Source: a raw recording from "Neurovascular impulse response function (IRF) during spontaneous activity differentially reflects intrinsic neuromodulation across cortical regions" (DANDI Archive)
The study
The authors image the dorsal cortex of awake, head-fixed mice during spontaneous activity, recording neuronal calcium, a neuromodulator (norepinephrine or acetylcholine) and hemoglobin together. They ask whether the coupling between neuronal activity and blood vessels depends on neuromodulation and arousal, and whether it differs across cortical regions.

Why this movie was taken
It is one recording of many, not chosen for its content, and may be uneventful. Male Thy1-jRGECO1a mouse, no stimulus. One hemisphere, front up, midline at right; the picture may be rotated or mirrored. Four simultaneous panels of the same field, brighter meaning more, left to right: neuronal calcium (jRGECO1a dF/F), acetylcholine (GRAB-ACh dF/F), total hemoglobin change (blood volume), deoxyhemoglobin change. Mouse (Thy1_293) and sensor are inferred, as the file's labels seem swapped with another mouse's; behaviour traces are therefore left out. Clip 0 to 37.4 s, 188 frames, about 0.2 s apart, each averaging two original frames of processed change-from-baseline data, smoothed, with a fixed grey scale per panel. Single cells are not resolved; no scale. Ruler-straight lines are not tissue; in panels 1-2, vessel outlines or dimming as vessels dilate can be artefacts. No motion or bleaching correction was added for this clip.

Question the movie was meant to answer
During spontaneous activity, how do calcium, acetylcholine, blood volume and deoxyhemoglobin each vary over time and across the cortex, and are their changes related?

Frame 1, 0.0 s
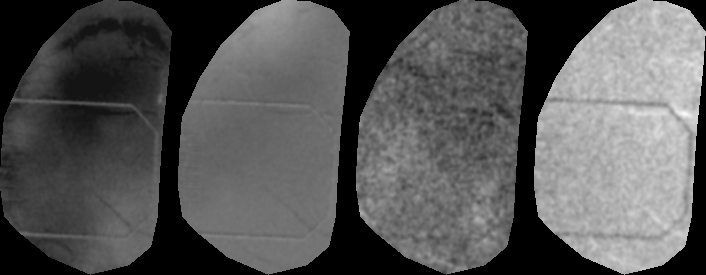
The dorsal cortex of one hemisphere, running from frontal and motor areas to visual areas, is idling in an awake mouse with no stimulus. Thy1-jRGECO1a reports calcium mainly in excitatory pyramidal neurons, pooled over many cells and their processes. GRAB-ACh reports acetylcholine, which in cortex comes largely from basal forebrain axons and is known to rise with arousal. From other work, active neurons and their neighbours signal arterioles to dilate, so about a second or two later blood volume rises, and oxygenated inflow outpaces oxygen use and washes out deoxyhemoglobin. Acetylcholine may also act on vessels directly or through interneurons, so the recording asks whether these four signals move together, and where.

At this moment the cortex looks quiet, especially in front. Calcium is lowest in frontal-motor cortex and somewhat higher in posterior and lateral cortex. Acetylcholine is nearly even, slightly higher at the frontal edge, so the two do not share a pattern. Blood volume is fairly low and patchy, while deoxyhemoglobin is relatively high almost everywhere, which fits weakly perfused, undilated cortex. Because vessels lag neurons, this probably reflects activity before the clip began, and one frame cannot establish coupling.

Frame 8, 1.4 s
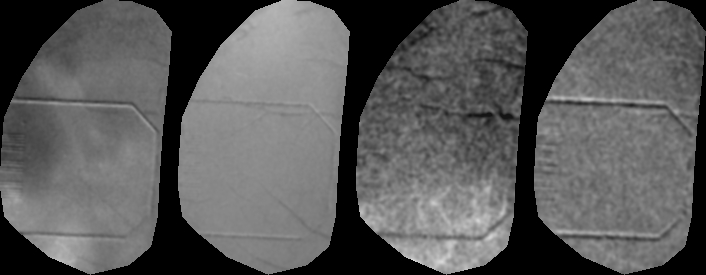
The cortex leaves its quiet state: pyramidal populations fire in rapid, shifting patches, then become more broadly active. Calcium in frontal-motor cortex rebounds within 0.2 s, falls again by 0.8 s as a posterolateral patch lights up, then rises over most of the hemisphere by 1.0 s and stays raised, except in a lateral area. The frontal low I noted was therefore a brief trough, not a lasting regional state.

Acetylcholine starts up with this broad firing and gains about 5% within 0.6 s. It rises everywhere, as expected of diffuse basal forebrain release, probably with rising arousal, but about twice as much in frontal and central cortex as at the posterior tip.

Blood volume first falls in front, then rises in posterior cortex from 1.2 s, which could be dilation following the earlier posterior calcium. Deoxyhemoglobin eases down, then drops everywhere between 1.2 and 1.4 s. Washout may contribute, but that step is very fast, nearly uniform and as large in blood-poor frontal cortex, so brain movement or a global change may explain part of it.

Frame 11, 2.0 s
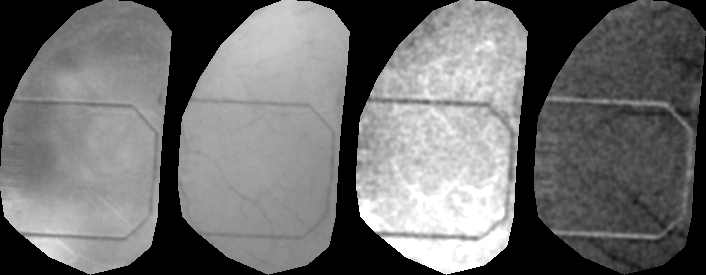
The cortical vessels now dilate, starting in posterior cortex and spreading forward over about half a second. Blood volume rises first along branching posterior vessels, probably pial arterioles, then in the surrounding tissue. By 2.0 s it is high even in frontal-motor cortex, which was lowest at 1.4 s. This follows the broad calcium rise by roughly 0.6 to 1 s, consistent with neurovascular coupling.

Deoxyhemoglobin regains part of its abrupt drop at 1.6 s, then falls almost everywhere by 2.0 s, lowest along a few posterior and medial vessels, probably draining veins. Fresh arterial blood is apparently outpacing oxygen use. This sustained fall, which accompanies the blood-volume rise, is better evidence of washout than the earlier abrupt step.

Pyramidal activity strengthens again at 1.6 s and keeps climbing over most of the hemisphere, with medial and anterolateral patches shifting. The lateral low-calcium area also gains blood, though somewhat less, so local firing alone may not set the dilation. Acetylcholine climbs steadily, by roughly another 3%, most in front, so it could contribute, but timing alone cannot show that. Its darkening vessel outlines probably reflect dilation.

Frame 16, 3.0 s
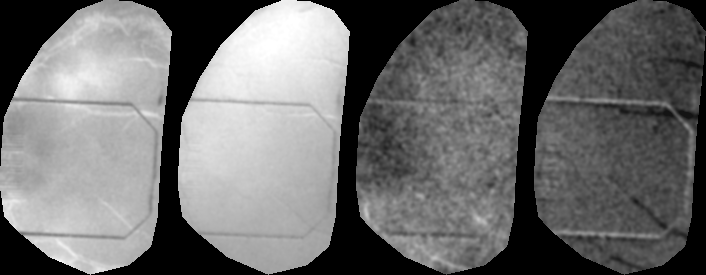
The dilation is short-lived: from 2.2 s the vessels give back most of their blood volume, even though pyramidal activity persists and acetylcholine climbs to its highest so far. Lateral cortex empties most by 3.0 s, while two posterior vessels hold blood longest. Deoxyhemoglobin bottoms out around 2.2-2.4 s, then edges up in tissue as blood volume falls, so washout is probably fading; the likely draining veins stay low, as expected if they still carry well-oxygenated blood downstream.

Calcium briefly outlines an arc beside the quiet lateral area at 2.2 s, dips in anterolateral cortex at 2.6 s, then rises strongly there and frontally by 3.0 s, filling much of the lateral gap.

Acetylcholine keeps rising throughout and roughly doubles between 2.0 and 3.0 s, strongest in front, where the brightest part reaches the top of the display scale. Less hemoglobin absorption could inflate this, but blood falls most laterally. The opposing trends of blood and acetylcholine could reflect vascular lag or arousal-linked constriction, perhaps noradrenergic, which is unmeasured here.

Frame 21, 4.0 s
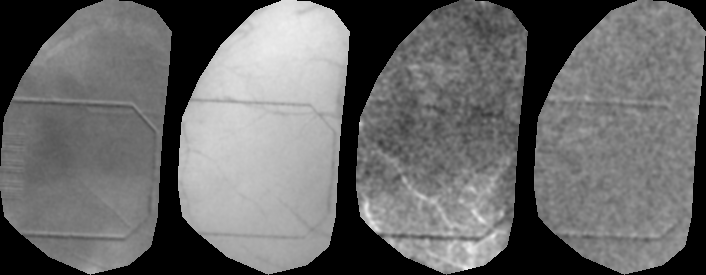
Pyramidal activity moves backward and then collapses. The anterolateral burst persists to 3.2 s, posterior, probably visual, cortex peaks at 3.2-3.4 s as the front fades, and by 4.0 s calcium is low almost everywhere, lowest laterally.

Vessels follow in similar order. Blood volume keeps falling until about 3.4 s, then faint branches fill anterolaterally by 3.8 s. At 4.0 s posterior vessels, probably pial arterioles, fill abruptly, about 0.6 s after the calcium peak there. This matching of place and lag supports local neurovascular coupling, although calcium is already low when the vessels fill.

Acetylcholine peaks at 3.2-3.4 s, strongest in front, and has lost only about a fifth of that level by 4.0 s, so it outlasts the burst and does not predict the posterior dilation alone. Its dark vessel outlines probably reflect absorption by added blood.

Deoxyhemoglobin climbs smoothly from its low and is most of the way back by 4.0 s, with the probable veins returning alongside tissue. This fits washout fading after the earlier dilation; the new posterior filling shows no separate washout yet.

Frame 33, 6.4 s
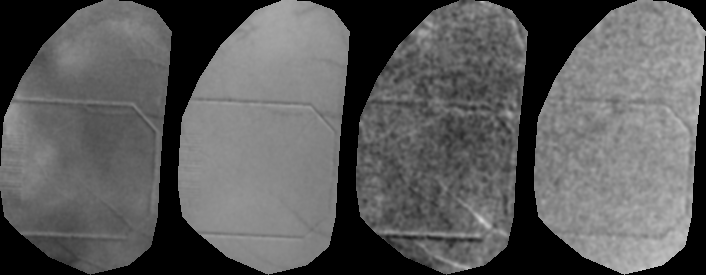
The cortex is coming down from the active bout, with one weak rebound on the way. With pyramidal firing low, the vessels lose blood within 0.8 s, most in central and medial cortex, and posterior filling fades last. Deoxyhemoglobin rises to a high by 4.8-5.2 s, including along posterior and medial vessels, as expected if inflow falls and draining veins carry less oxygenated blood. This opposite swing supports the washout idea.

Acetylcholine falls almost everywhere until 5.2 s, most in front, probably as arousal eases and the transmitter is broken down. Reduced blood absorption would brighten the sensor, so it cannot explain this fall.

Pyramidal activity returns laterally at 4.8-5.2 s. At 5.4 s most of the cortex behind the frontal edge fires briefly, and acetylcholine steps up by about 1% before draining again and losing most of its frontal excess. Blood volume recovers broadly, peaking at 5.8-6.0 s, with a strong gain where the lateral patch had fired. This supports local coupling, but recovery had already begun by 5.2 s along the quiet frontal edge, so a wider drive, perhaps arousal, contributes. Deoxyhemoglobin falls as blood returns. By 6.4 s, when weak firing remains in lateral and anterolateral frontal patches, blood drains and deoxyhemoglobin begins to rise.

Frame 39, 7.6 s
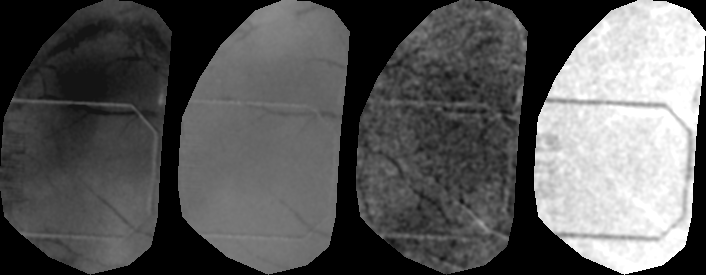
The cortex slides into a deeper low, with vessels constricting as acetylcholine falls further. Pyramidal firing flares laterally at 6.6 s, spreads to lateral and medial cortex at 6.8 s, then shrinks to a brief anterolateral frontal burst at 7.2 s. By 7.6 s calcium drops almost everywhere, deepest in frontal-motor cortex.

Blood volume falls, most clearly by 7.0 s, when a branching central-posterior vessel, probably an arteriole, stands out as losing blood. This comes just after the calcium flare and before the calcium collapse, so that collapse cannot be its cause. It is probably a delayed undershoot from the earlier bout, or loss of arousal-linked vascular drive.

Deoxyhemoglobin climbs over about 1.2 s to near the top of its scale, including along a posteromedial vessel, probably a vein. Reduced inflow with continued oxygen use would do this. However, the rise is nearly uniform, several times larger than the loss of blood volume, and continues after 7.0 s while volume no longer falls. Slower flow or another hemisphere-wide fall in oxygenation probably adds to the constriction.

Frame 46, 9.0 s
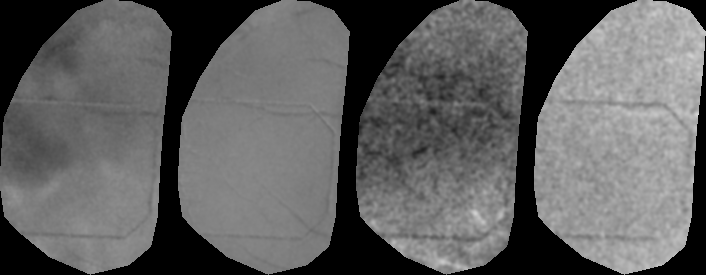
The cortex leaves its low as posterior vessels dilate, before acetylcholine clearly recovers. Pyramidal activity rises briefly in posterior cortex at 7.8 s while frontal and central cortex stay low. Branching posteromedial vessels, probably arterioles, then fill from 8.0 s and stand out most at 8.6 s, with blood also rising in nearby tissue. The matching place and the 0.8 s delay to the peak support local coupling, but blood had begun to recover by 7.8 s, so a wider recovery probably started the filling. Frontal calcium recovers by 8.4 s, yet central and much of frontal cortex stay low in blood through 9.0 s, so coupling looks regionally uneven or slower there.

Acetylcholine climbs across the hemisphere after about 8.4 s, least at the frontal edge, probably with renewed arousal. By 9.0 s calcium is broadly raised, except in lateral and anterolateral patches.

Deoxyhemoglobin falls everywhere, including blood-poor central cortex, so local dilation cannot explain it all; faster flow or a global change in oxygenation probably contributes. The posteromedial vein starts from a higher level but begins clearing together with tissue, so it gives no clear sign of delayed downstream washout.

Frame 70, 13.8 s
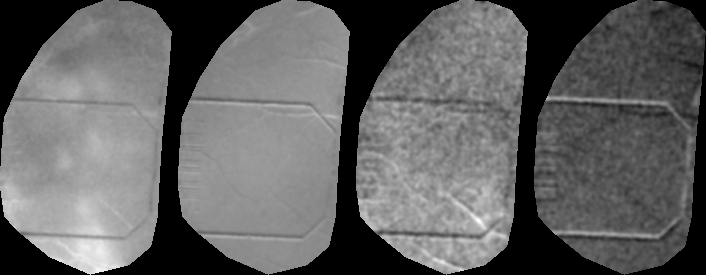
The cortex's partial recovery fails: acetylcholine sinks to its lowest so far, then a broad reactivation begins. Pyramidal firing shrinks to lateral and small medial patches by 10.6-11.4 s. Acetylcholine falls most in frontal-medial cortex through 12.2 s, so its release or clearance is not even. Low blood there would brighten the sensor, so absorption cannot explain the fall.

Blood volume drops broadly by 11.2-11.4 s as deoxyhemoglobin climbs, consistent with weaker inflow. By 12.2 s posterior and lateral vessels refill while acetylcholine is at its low, so that early dilation needs another drive, perhaps the lateral firing locally.

Calcium and acetylcholine then jump together at 13.0 s, with acetylcholine climbing fastest in front, where it had sunk deepest, probably as arousal returns. By 13.8 s firing is strongest posteriorly, posterior vessels are engorged, and deoxyhemoglobin has plunged, lowest along medial vessels, probably veins. The plunge starts at about 12.8 s, after the vessels began refilling and just before the broad firing, which fits washout but not a purely firing-driven fall.

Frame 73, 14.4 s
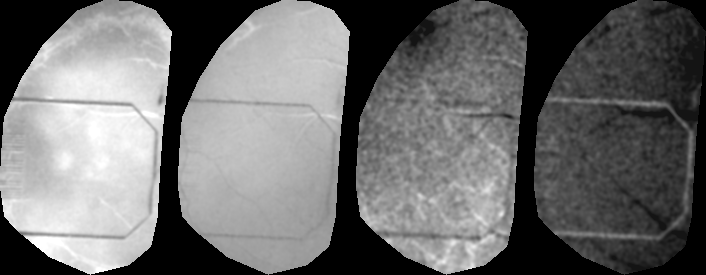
The cortex enters its strongest activation so far, probably an arousal or movement bout. Pyramidal firing jumps within 0.2 s, strongest posteriorly and at a compact central-lateral focus. By 14.2 s it recruits neighbouring medial patches, and by 14.4 s it spreads into the cortex ahead of them, while the lateral area and frontal edge lag. The fixed foci may be somatosensory areas driven by self-movement, though behaviour is not shown.

Acetylcholine rises more smoothly and in every region through 14.4 s, about three times more in front than at the posterior tip, so broadly coordinated release is still regionally graded on top of this patchy firing.

Posterior vessels fill into a fine branching network by 14.4 s, probably driven partly by posterior firing before 13.8 s. The newly active central and frontal cortex has not yet gained comparable blood, as expected from vascular lag. An anterolateral patch at the frontal edge instead loses blood and stays below its earlier level through 14.4 s although it too is firing. Its partial rebound at 14.2 s is shared by the whole hemisphere, so the loss itself is probably real, either constriction or blood diverted to active cortex.

Deoxyhemoglobin falls further, deepest in medial frontal cortex at 14.2 s, where little blood has arrived; local volume gain cannot fully explain that.

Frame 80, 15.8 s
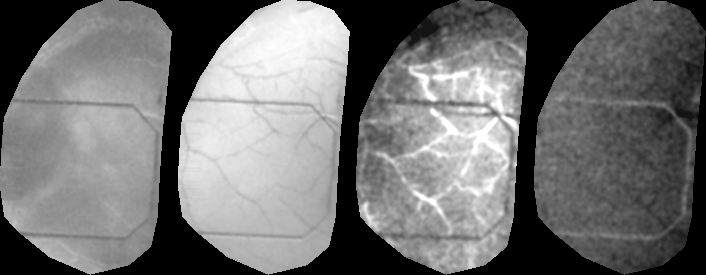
The activation now recruits the surface arterial tree of central and motor cortex. Pyramidal firing concentrates in motor and medial central cortex at 14.6-14.8 s as posterior firing eases, dips, returns there at 15.4 s, then collapses by 15.8 s. Branching vessels, probably pial arterioles, fill forward from posteromedial cortex, reaching central cortex by 15.2 s and motor cortex by 15.4 s, about 0.6-0.8 s after calcium. They keep filling at 15.8 s, extending laterally beyond the firing, perhaps through dilation conducted along vessel walls.

Acetylcholine climbs to its highest, strongest in front, where part of the cortex reaches the top of the display scale, and outlasts the firing; the vessel outlines crossing it are probably absorption. Yet the frontal edge loses blood to a low at 15.4 s and remains poor at 15.8 s, so acetylcholine alone does not predict dilation, though low absorption there may inflate it. This persistence supports real frontal constriction or diversion of blood.

Deoxyhemoglobin eases up by 15.6 s despite arterial filling but stays far below its starting level. Washout therefore probably continues, partly offset by high oxygen use.

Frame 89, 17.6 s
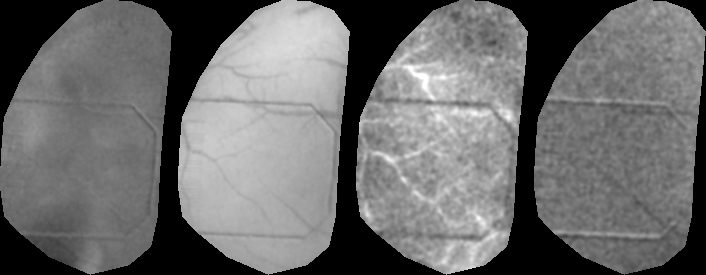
The bout ends with one more burst, followed by a second, more diffuse filling of the vessels. Pyramidal firing rebounds from 16.0 s, peaks at 16.4-16.6 s in anterolateral motor and lateral-central, probably somatosensory, cortex, and shifts to the posterior tip by 16.8 s. By 17.2 s it is low almost everywhere, so the collapse I noted at 15.8 s was only a pause.

Medial and posterior arterioles lose blood during this burst, probably recovering from the earlier firing. Anterolateral and lateral branches and central tissue then refill by 17.0-17.2 s, and posterior-tip vessels by 17.4-17.6 s. Each follows local calcium by about 0.6-0.8 s, again supporting local coupling.

Acetylcholine peaks around 16.6 s, strongest in front, with the frontal edge still poor in blood, then declines as frontal blood recovers. Absorption may exaggerate this, but acetylcholine keeps falling from 17.2 to 17.6 s without a comparable blood gain, so waning release is likely.

Deoxyhemoglobin jumps almost uniformly between 16.2 and 16.8 s as medial and posterior arterioles empty, then levels off while vessels refill, consistent with weaker and then restored inflow.

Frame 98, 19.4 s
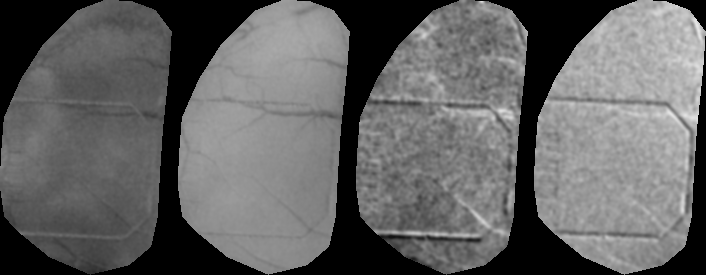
The bout gives way to quiet: acetylcholine drains from the cortex and the arterioles empty, despite one more brief round of firing. Pyramidal activity rises broadly at 18.0 s in anterolateral motor and lateral-central cortex, narrows to patches including a compact medial-central focus by 18.2 s, and mostly fades by 18.8 s. Acetylcholine regains about 1% as this firing peaks, then falls steadily in every region from 18.2 s, most in frontal-motor cortex. Blood volume falls too, so increased absorption is unlikely to explain this; waning release with arousal probably does.

The central arterioles lose blood by 18.0 s, just as firing resumes. Blood then recovers diffusely around the anterolateral branches at 18.4 s and in central tissue by 18.8 s, consistent with weak, lagged local coupling, before volume drops again by 19.4 s.

Deoxyhemoglobin steps up at 18.2 s, pauses while blood partly recovers, and climbs again from 19.2 s. A transverse medial vessel and an oblique posteromedial one retain blood and gain deoxyhemoglobin, as expected of veins carrying less oxygenated blood once inflow falls.

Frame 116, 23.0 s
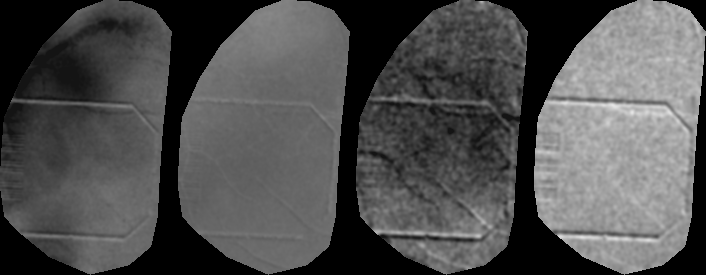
The cortex settles into quiet as acetylcholine drains away, yet one brief cortex-wide reactivation interrupts it. Firing appears as a compact anterolateral frontal patch at 20.0 s and moves to lateral-central and posterior cortex at 20.6 s. At 21.0 s most of the cortex becomes more active, strongest laterally, and acetylcholine gains about 4% within 0.6 s, roughly 7% in front and 2-3% behind, probably a short arousal. Firing collapses by 21.4 s, leaving an anterolateral frontal-edge flare at 21.8 s. Deep troughs follow, broadly frontal and central at 22.0 s, medial-central at 22.4 s and anterolateral by 23.0 s. Acetylcholine sinks again, and blood also falls late, so absorption cannot explain that decline.

Central arterioles empty at 20.0 s, as the transverse medial vein shows high deoxyhemoglobin, fitting reduced inflow. Posteromedial cortex refills by 20.8 s, after the posterior firing, and stays filled to 22.0 s while deoxyhemoglobin falls. Neither the 21.0 s event nor the frontal-edge flare brings clear extra frontal filling: arterioles constrict across frontal and central cortex by 22.4-23.0 s, and deoxyhemoglobin rises again. Coupling is therefore regionally uneven, and falling arousal-linked drive probably overrides brief local firing.

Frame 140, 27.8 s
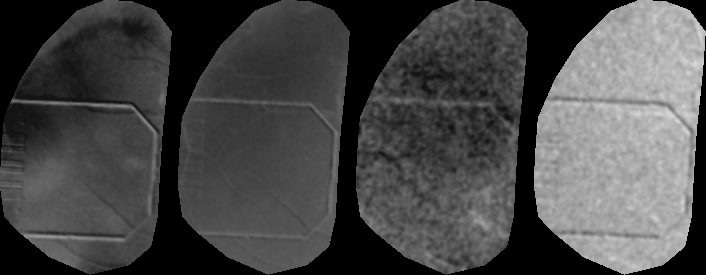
The cortex interrupts its slide into quiet with two short reactivations, then sinks back as acetylcholine wanes. Posteromedial arterioles fill by 23.8 s, while acetylcholine is still low and before firing rises broadly, so their dilation needs another drive, perhaps earlier local activity. Pyramidal firing and acetylcholine are then both raised at 24.6 s, and blood volume is high across most of the hemisphere by 25.4 s, consistent with lagged coupling plus a brief arousal. Deoxyhemoglobin falls from 24.8 to 25.4 s as the vessels fill, as washout predicts.

Firing narrows to lateral cortex at 25.4 s, then shifts backward by 26.2 s, yet blood volume falls there too as acetylcholine drops. This supports my suggestion that waning arousal-linked drive can outweigh local firing. Calcium collapses in frontal and medial-central cortex only by 27.0 s, after the blood loss has begun. At 27.2 s calcium rebounds for a moment almost everywhere and acetylcholine regains about 2%, but firing is low again by 27.4 s and the vessels hold no lasting gain. By 27.8 s lateral-central firing partly recovers, but acetylcholine and frontal-central blood stay low and deoxyhemoglobin stays high.

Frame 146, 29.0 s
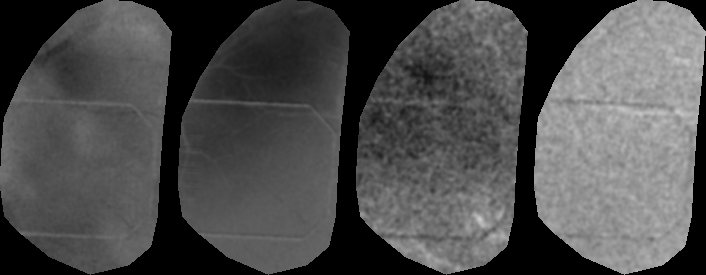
The cortex splits front to back: acetylcholine drains from frontal cortex while posterior vessels dilate. Pyramidal firing recovers broadly by 28.2 s, except in a compact anterolateral frontal patch. That patch fills briefly at 28.4-28.6 s as a central strip flares, then falls quiet again at 28.8 s. Acetylcholine sinks steadily in front and less behind, leaving a clear gradient by 29.0 s. Blood is also low in front, which would brighten the sensor, so absorption cannot explain the fall; release there is probably waning.

Posterior and posteromedial vessels fill from 28.2 s and peak around 28.4-28.6 s without an acetylcholine rise, perhaps driven by earlier lateral-posterior firing. Blood stays low in front, lowest by 28.4-29.0 s in the same patch where firing had been missing. This matching place suggests that local coupling also works downward, through reduced dilation, although the brief refiring is too recent to test its vascular effect. Deoxyhemoglobin eases slightly and almost uniformly, with no matching posterior washout.

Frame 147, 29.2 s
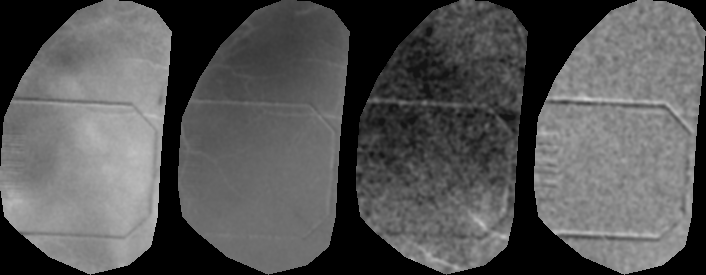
The cortex breaks out of its low state: pyramidal populations across most of the hemisphere fire together within 0.2 s, probably at the start of a new arousal or movement bout. Calcium rises most in medial, central and posteromedial cortex, while a lateral area and the anterolateral frontal patch lag. Blood loss could brighten the sensor, but the lateral area is also blood-poor and stays dimmer, so absorption does not explain this pattern.

Acetylcholine jumps by about 4% in the same 0.2 s, its fastest rise so far, in every region. Frontal-motor and central cortex gain about 5-6% and the posterior tip under 3%, although the front remains lowest. Stray calcium-indicator light makes up only about 3-9% of the sensor signal in this kind of microscope (PMC11177117), too little to explain such a step, so release has probably restarted.

Vessels have not yet answered. Blood volume falls further over most of the hemisphere, with posteromedial vessels still filled, as expected if vascular lag outlasts this interval. The anterolateral refiring at 28.4-28.6 s has brought no filling about 0.6-0.8 s later, so brief firing seems insufficient there.

Deoxyhemoglobin drops uniformly without added blood, too early for dilation-driven washout, so movement or a global change may contribute.

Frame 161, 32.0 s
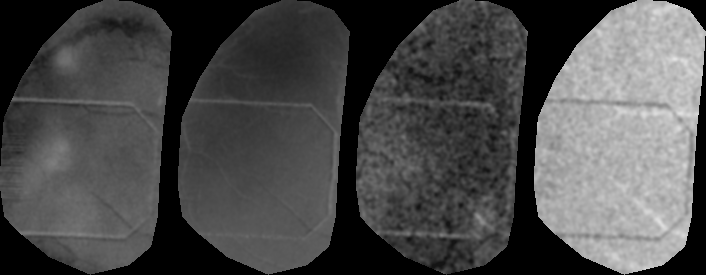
The new arousal bout I suggested at 29.2 s is brief: one cortex-wide burst, one vascular response, then a return to the low state. Pyramidal firing shrinks to medial-central and posterior patches by 29.6 s and is mostly low by 30.2 s. Acetylcholine keeps rising to about 29.8 s, then drains, deepest in front by 32.0 s. Blood is low by then, so absorption cannot explain the decline.

Posterior vessels fill by 29.6 s, and blood peaks across most of the hemisphere at 30.0 s, about 0.8 s after the burst. Lateral and anterolateral cortex, which had fired least, lose blood first by 30.6-31.0 s, while medial cortex holds it longer, again suggesting local coupling.

Lateral firing strengthens at 31.0 s and persists as a lateral-central patch. Tissue there regains blood by 32.0 s, about 0.6-0.8 s after its 31.2-31.4 s burst, while medial cortex stays empty, so local dilation probably survives low acetylcholine.

Deoxyhemoglobin falls as blood enters, reaching a low at 30.2-30.4 s, then climbs broadly as the vessels empty, most along the blood-retaining posteromedial vein. Reduced inflow fits this rise.

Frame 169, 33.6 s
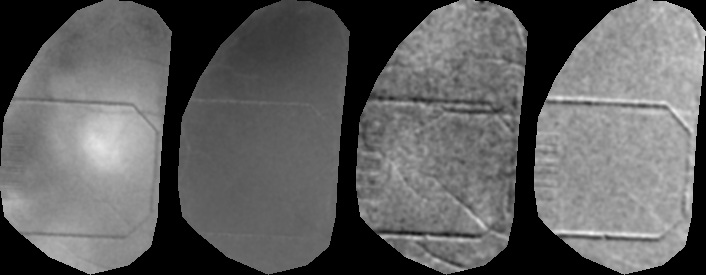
Two lateral cortical areas stay active while the rest idles, and local blood supply appears to follow even as acetylcholine falls to its lowest so far. Pyramidal populations in the anterolateral frontal patch and the lateral-central patch strengthen together at 32.2 s, then both dip and recover by 32.8 s. They may be linked motor and somatosensory areas, perhaps orofacial. From 32.6 s blood volume is raised in both patches while medial and intervening tissue stays low. This refines my 29.2 s reading: anterolateral vessels probably need sustained or repeated firing, not high acetylcholine.

By 33.4 s those patches give way to broad firing, which by 33.6 s concentrates strongly in medial-central cortex. Acetylcholine rises alongside by more than 5% within 0.4 s, most in frontal-motor and central cortex, although the front remains lowest, probably marking another arousal. The medial-central focus is too recent for its vessels to have answered; blood volume steps up at 33.6 s in every region at once and vessel outlines sharpen, so movement probably contributes to that frame.

Deoxyhemoglobin eases almost uniformly, showing no washout confined to the two blood-gaining patches.

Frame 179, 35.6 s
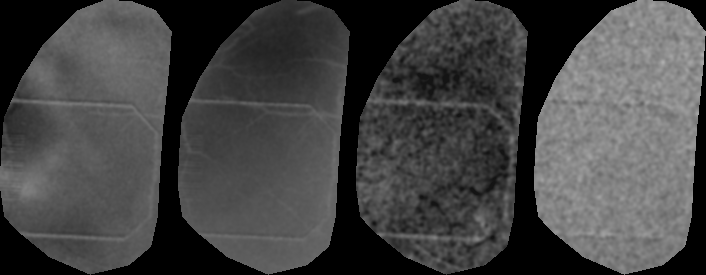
The cortex answers the medial-central burst with one brief vascular pulse, then constricts as acetylcholine wanes. Pyramidal firing at that focus collapses by 34.0 s, and blood rises through central and posteromedial cortex, outlining branching arterioles by 34.2 s. That is about 0.6 s after the focus, consistent with local coupling, though the filling extends behind it. By 35.6 s a branching vessel there stands out as depleted, evidence of true constriction after dilation.

Deoxyhemoglobin falls as blood enters, reaching its low at 34.4 s, close to the blood peak. An oblique posteromedial vessel, probably a vein, falls further than the tissue but at the same time, as washout predicts without a visible downstream delay, before levels rise again.

Firing shifts laterally by 34.2 s and continues there to 35.0 s, yet lateral blood falls with the rest, so this modest firing did not hold its vessels open. Firing then flares along the frontal edge and laterally at 35.2 s; blood is still falling there at 35.6 s, too soon to judge its vascular effect. Acetylcholine sinks further, deepest in front, despite reduced absorption, so waning arousal probably outweighs the lateral firing; the suspected new arousal was very short.

